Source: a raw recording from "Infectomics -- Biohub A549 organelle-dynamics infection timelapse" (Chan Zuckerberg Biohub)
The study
The archive films live A549 human lung adenocarcinoma cells carrying fluorescent reporters, uninfected or given Zika or dengue virus, in 3D over time on Mantis, a label-free and light-sheet microscope. This experiment, with the SEC61B marker, has dengue virus (MOI 5, 30 fields) and uninfected control (6 fields). Some labels of other wells are doubtful.

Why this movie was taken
It is one field of well D3, labelled dengue virus, MOI 5, from a systematic collection; it was not chosen for what it shows and may be uneventful. Left panel: fluorescence, green = SEC61B (endoplasmic reticulum), magenta = pAL40 (viral infection reporter). From general knowledge, not the record, such sensors are anchored in the endoplasmic reticulum and move into the nucleus once the viral protease cuts them. Right panel: label-free phase of the same field, one plane. 0.227 µm per pixel; 67 frames, 30 min apart, 3 to 36 h after infection, if the archive's 'hours post perturbation' marks the first frame. The fluorescence projection may not span the cells' whole depth; gamma is 0.7, contrast is fixed and the brightest parts can saturate. Bleaching, drift and focus are uncorrected.

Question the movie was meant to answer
Do the endoplasmic reticulum marker, the reporter's location and brightness, and cell shape and number change over time after dengue virus is added, and if so when and in which cells?

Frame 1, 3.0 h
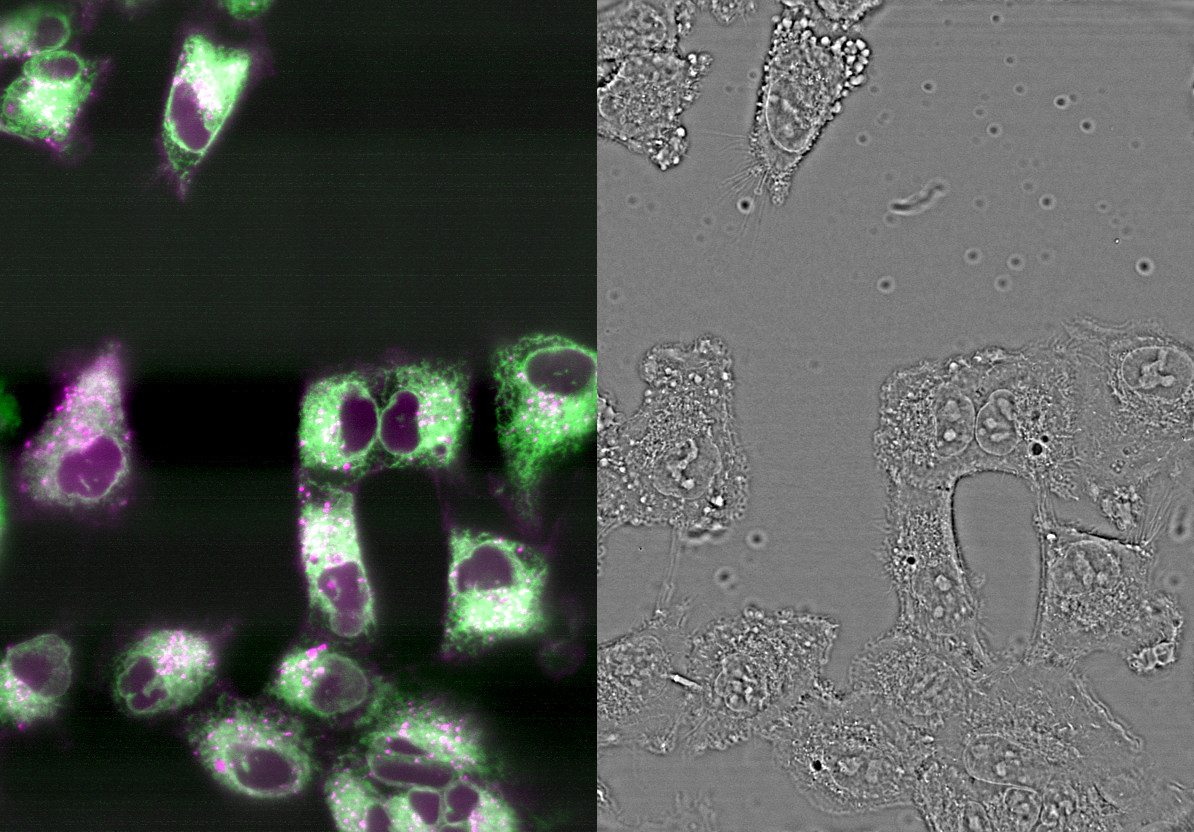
These A549 lung epithelial cells are at an early stage of infection, with their endoplasmic reticulum (ER) still organised normally. SEC61B, a subunit of the channel that passes new proteins into the ER, outlines the nuclear envelope, a dense mass beside each nucleus and, in the flatter cells, a lacy network of peripheral tubules.

Dengue virus depends on this organelle. In other work, it enters by endocytosis, its RNA is translated at the ER into one polyprotein, and the viral protease NS2B-NS3 helps cut it up while ER membranes are remodelled into replication sites. If pAL40 works like a published ER-anchored sensor, that protease would release it from the ER into the nucleus (PMC9640912).

No clear release is visible at 3 h: pAL40 lies in the cytoplasm and bright puncta, probably endosomes, lysosomes or aggregates, while nuclei hold only a weaker, even signal. That signal is the baseline, and it cannot show which cells have taken up virus. Expression varies: one isolated cell has much pAL40 and little SEC61B, so each cell is best compared with itself.

Phase shows mostly spread, adherent cells with intact nuclei and nucleoli, and open space for migration. The upper cells and the isolated cell have vesicle-studded or blebbing edges, which alone do not indicate infection. Two closely apposed nuclei may belong to recent daughters or one binucleate cell.

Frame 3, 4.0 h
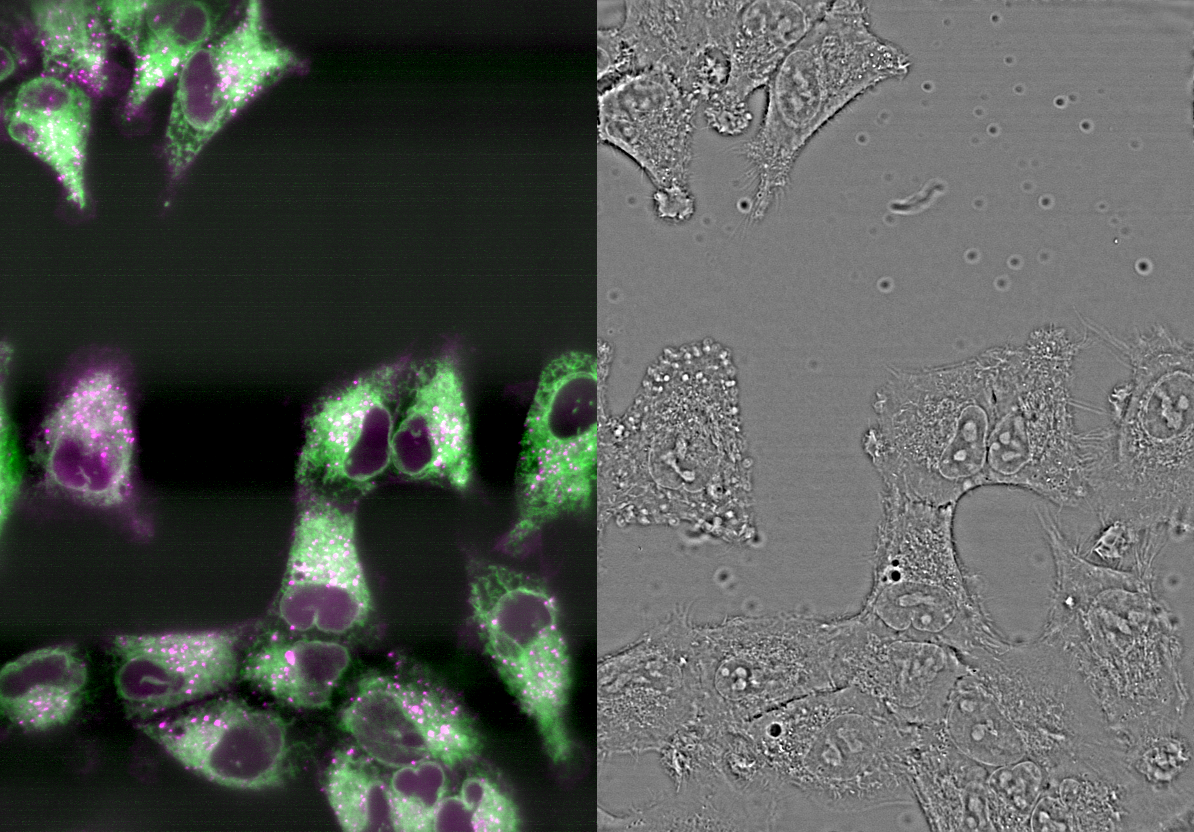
The cells are mostly crawling and respreading, with no sign yet of viral protease activity. pAL40 stays in cytoplasmic puncta that shift position from frame to frame, and the nuclei keep their faint baseline. This fits an early stage in which little viral protein has been made, although it cannot show which cells carry virus.

The upper cell loses most of its blebbed margin, draws out a thin tail by 3.5 h and is broader by 4 h, so its blebbing was reversible and probably reflected cortical contraction rather than death. Neighbours move in beside it. The cell right of the open gap elongates and its dense ER spreads along the new axis, while lower cells flatten into closer contact.

In the bridging cell the nucleus turns crosswise and becomes notched, its SEC61B-lined envelope still continuous; cytoskeletal forces probably deform it. The two apposed nuclei now have more separate ER masses and a partial seam in phase, favouring two adjoining cells, perhaps sisters, over one binucleate cell.

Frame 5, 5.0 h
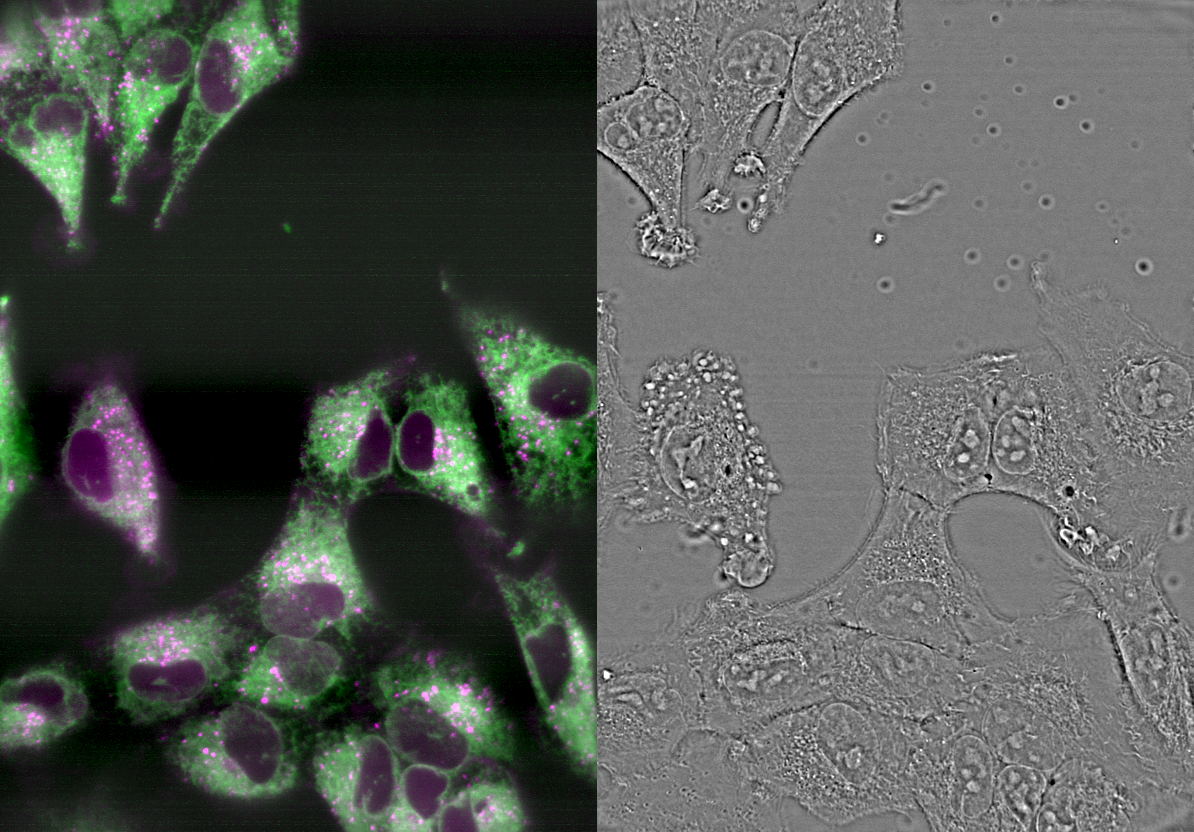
The cells keep migrating and respreading, still with no sign of viral protease activity. pAL40 remains in cytoplasmic puncta and no nucleus gains it clearly. The greyer haze over parts of some lower nuclei contains SEC61B as well, so it probably comes from ER above or below the nucleus.

The large cell at the right edge changes most: it pulls in its lower tail and pushes a broad ruffling front into open space by 4.5 h, which narrows to a point by 5 h. Its ER spreads into a lacy network as the cell flattens, consistent with tubules extending along microtubules. The right-hand paired cell reaches along the gap toward its neighbour, whose nucleus is squeezed and indented.

The bridging cell broadens and its deep nuclear notch largely relaxes by 4.5 h, supporting reversible mechanical deformation. The upper cells draw out long, ER-filled processes with ruffled tips. The isolated pAL40-rich cell narrows and its margin becomes more vesicular, which could reflect retraction or stress but does not identify infection.

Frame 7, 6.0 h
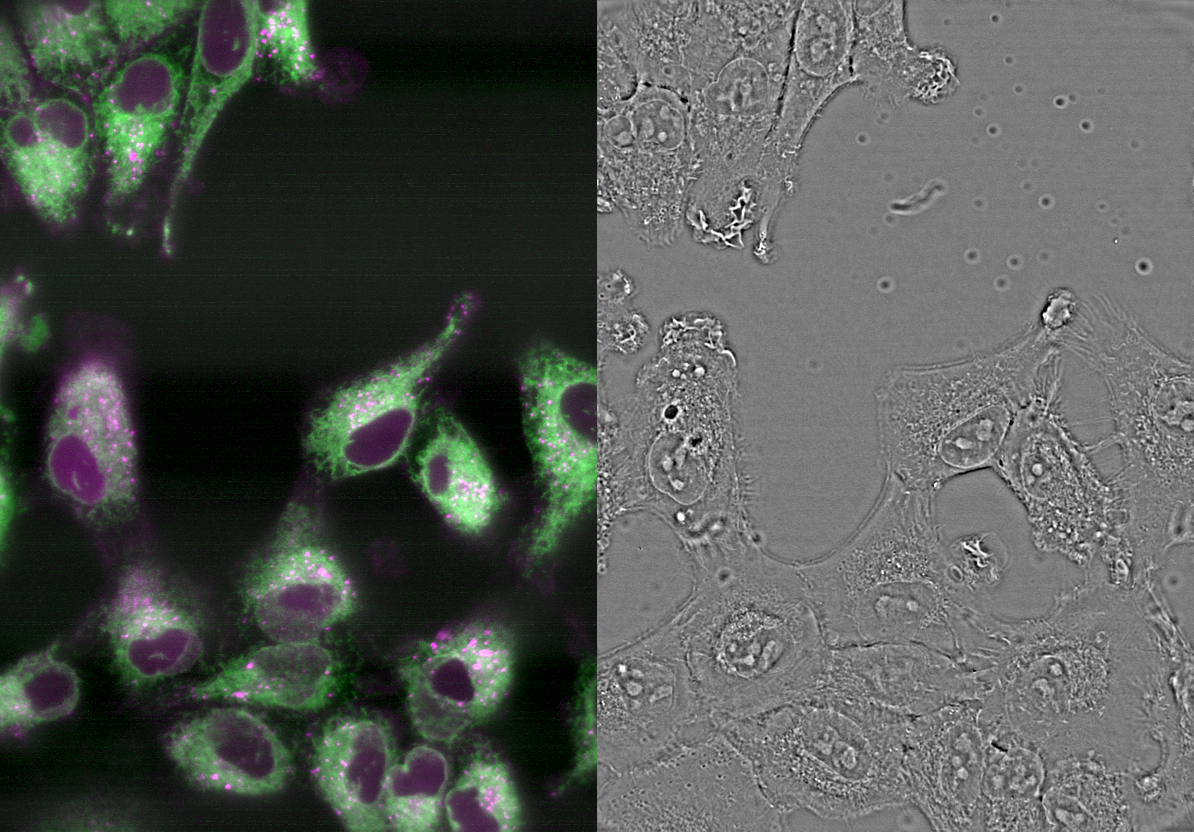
The cells are reshaping their leading edges, with no convincing sign of viral protease activity. The paired cells pull apart: their nuclei separate by 5.5 h, and by 6 h the left one extends a long, ER-filled arm with a ruffled tip while the right one narrows around dense ER. This confirms two cells. The isolated pAL40-rich cell loses its vesicular margin by 5.5 h and has a broad ruffled front at its upper end by 6 h, so its earlier state was not progressive injury.

Several ruffles, including this front, carry a faint pAL40 haze but little SEC61B. Some pAL40 may therefore be soluble or on other membranes, which could also explain the nuclear baseline and argues against all of it being ER-anchored.

The two-toned nuclei of the bridging cell and a lower cell have greyer zones that contain SEC61B, again favouring overlying ER over reporter entry. A lower-right cell largely leaves the field, so its loss is not death.

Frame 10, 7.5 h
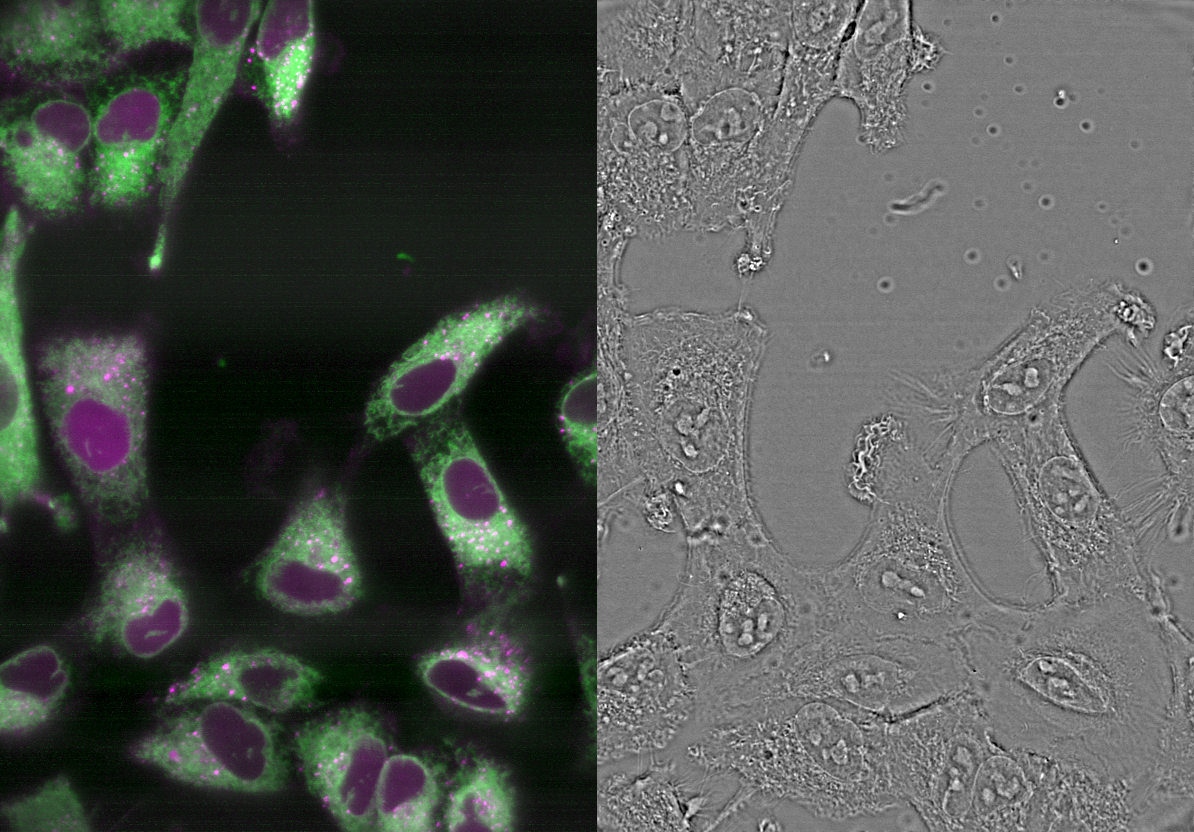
The cells keep spreading, and the isolated pAL40-rich cell becomes the first candidate for reporter entry into the nucleus. Its front broadens into a flat sheet by 7 h, while its nucleus grows wider and brighter in pAL40 at 7 and 7.5 h, beyond its neighbours. Early viral protease cleavage could do this, but this nucleus was already among the brighter ones. Flattening, which brings more of the nucleus into the imaged depth, or soluble reporter in a high expresser could look the same, and cytoplasmic puncta remain. A sustained rise would favour cleavage.

The right-hand paired cell flattens between 6.5 and 7 h: its nucleus comes clear of overlying ER, dense ER gathers below it, and lacy ER fills both ends. The bridging cell's grey nuclear zone shrinks and is gone by 7.5 h, supporting overlying ER as its source. This cell also throws up a ruffle with faint pAL40 but little SEC61B. Near the right edge, the large cell withdraws, leaving fine, probable retraction fibres.

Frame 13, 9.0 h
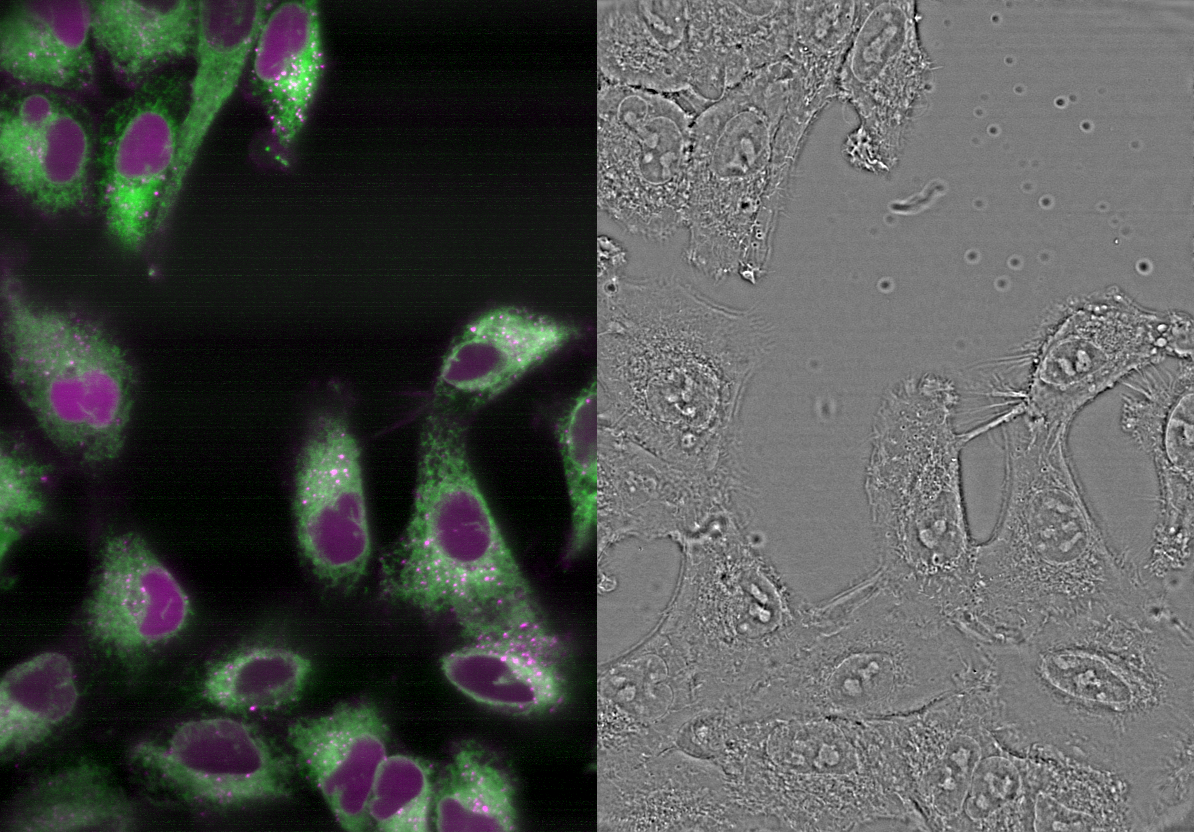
Several cells now gain pAL40 in their nuclei, the best evidence so far for viral protease activity. In the pAL40-rich candidate, the nuclear rise is sustained, reaching about three times its 5 h level by 9 h while cytoplasmic signal falls by about half and puncta become sparser. The cell below it follows, most clearly at 9 h, as do several upper cells, while many right-hand and lower nuclei stay dim. Cleavage should release reporter in this uneven, cell-by-cell way, and in other work a similar ER-anchored reporter starts entering nuclei about 8 h after dengue infection but not in mock-infected cells (PMC9640912). The candidate's nucleus also becomes smaller and more lobed, which could concentrate soluble reporter, and height or focus could contribute. Yet over these hours nuclei stay poor in pAL40 in an uninfected field, and in a field from a control-like well of doubtful label, so protease cleavage is the likelier cause.

SEC61B still shows no clear ER collapse. The bridging cell elongates and moves toward its right-hand neighbour, narrowing the gap; its nucleus turns upright and re-folds, with SEC61B-lined creases that probably mark envelope invaginations. That neighbour spreads its ER into a broader base. One upper cell's long tail largely loses its ER by 8 h, probably through retraction.

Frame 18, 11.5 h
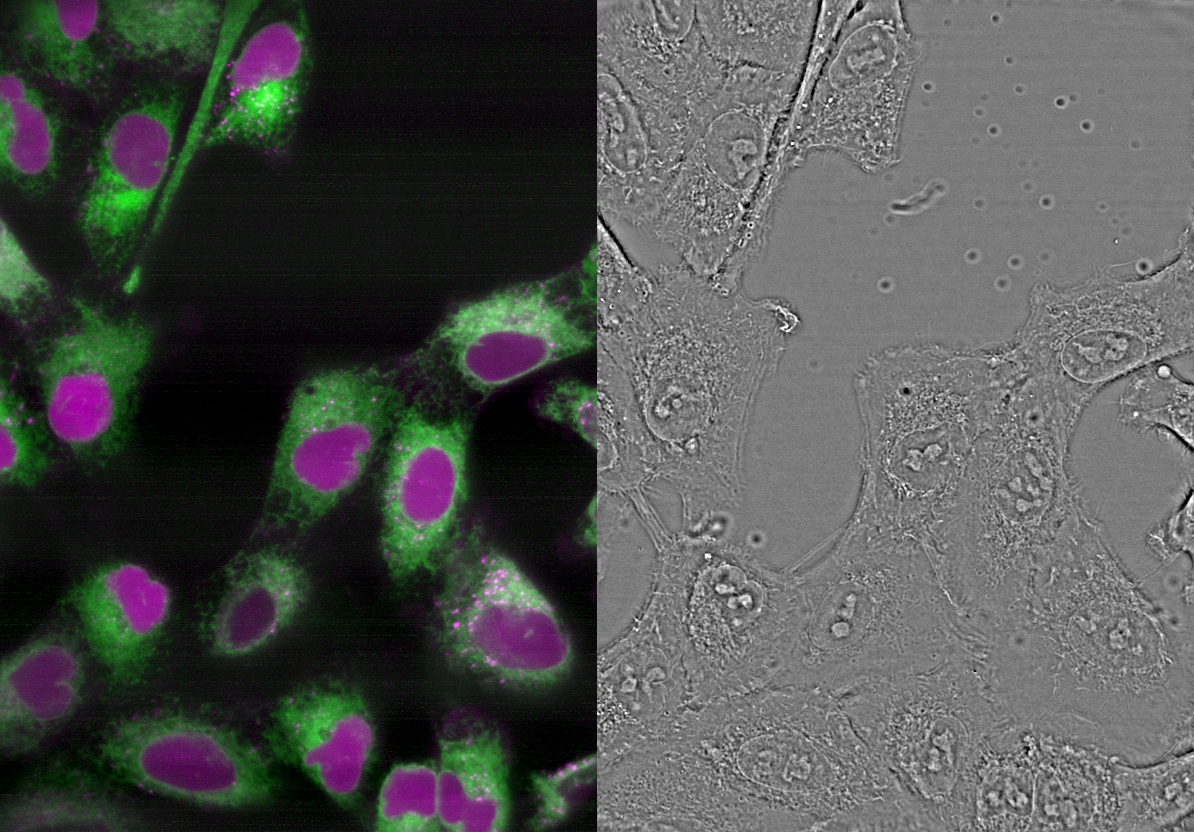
Nuclear pAL40 entry spreads to more cells, and the cytoplasm now loses reporter as the nucleus gains it. The bridging cell and its right-hand neighbour brighten together and gradually from 9.5 to 11.5 h, their nuclear signal roughly doubling; in both, puncta thin out and the cytoplasm is left mainly with SEC61B. This reciprocal shift fits ER-anchored reporter being cut by the viral protease better than flattening or nuclear shrinkage alone, since the neighbour's nucleus does not shrink as it brightens. Several bottom-edge nuclei also brighten, while the small cell below the bridging cell stays dim and the lower-right cell keeps many puncta despite a modest nuclear rise. Unequal viral protein production could explain this staggering, though nothing here stains the virus itself.

The cells stay motile, with no ER collapse. The bridging cell spreads and closes the gap with its neighbour by 11 h, where lacy ER fills the thin margins. The long upper cell narrows into a dense, ER-filled cable, probably under tension.

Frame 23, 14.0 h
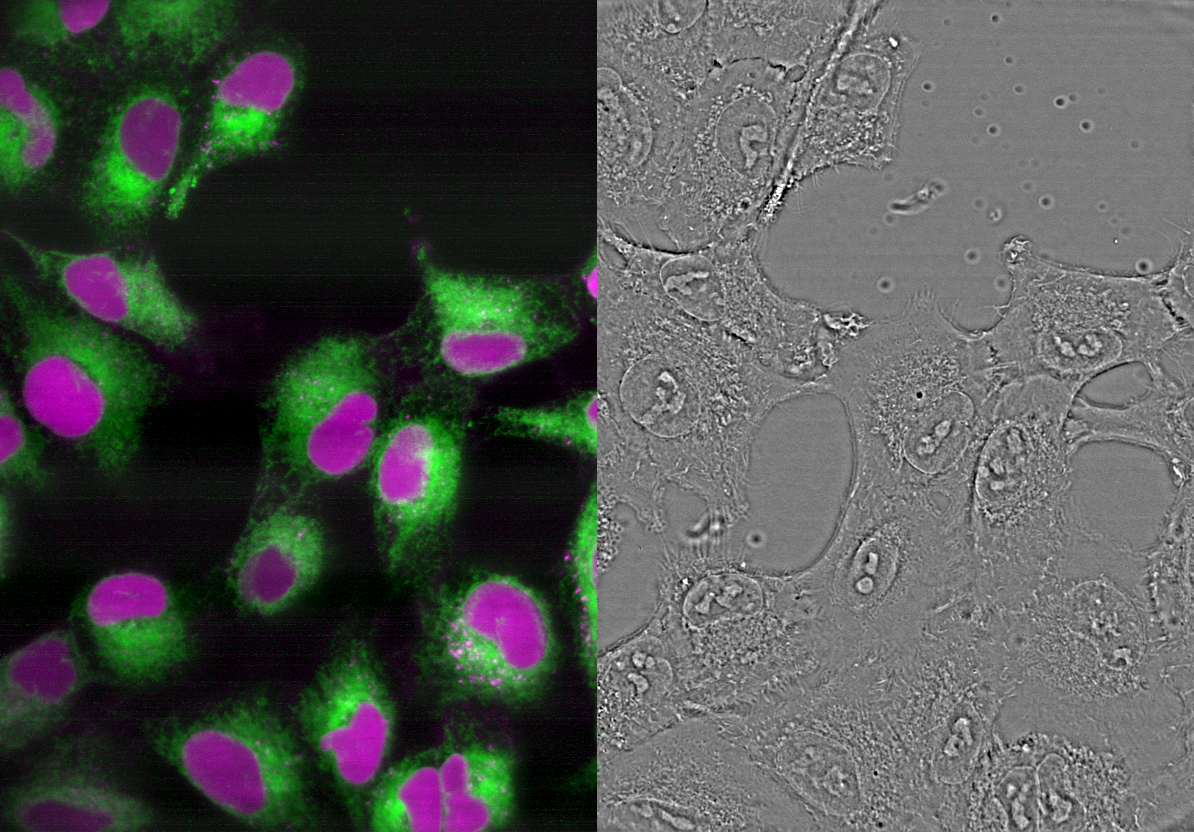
Nuclear pAL40 entry reaches the late responders. The lower-right cell, which had kept its reporter mostly outside the nucleus, brightens there progressively, most clearly from 13 h. Its mixed pAL40 and SEC61B haze shifts toward SEC61B alone, though a cluster of puncta beside the nucleus persists. Those puncta may be lysosomal or aggregated reporter that the protease cannot release. Its nucleus also narrows and bends, so some concentration may add to the rise. The uppermost right-hand cell shows the same exchange by 13.5 to 14 h, and a left-edge cell that slides into view also gains nuclear signal. The small cell below the bridging cell remains dim, so timing still differs between cells.

The bridging cell's right-hand neighbour draws its ER to one side and partly over its nucleus, making that nucleus look paler without reporter export. The left-edge cell reaches the bridging cell, helping enclose an oval cell-free gap. The upper cable's ER shortens and becomes beaded, probably as a trailing process retracts. No cell visibly dies or divides.

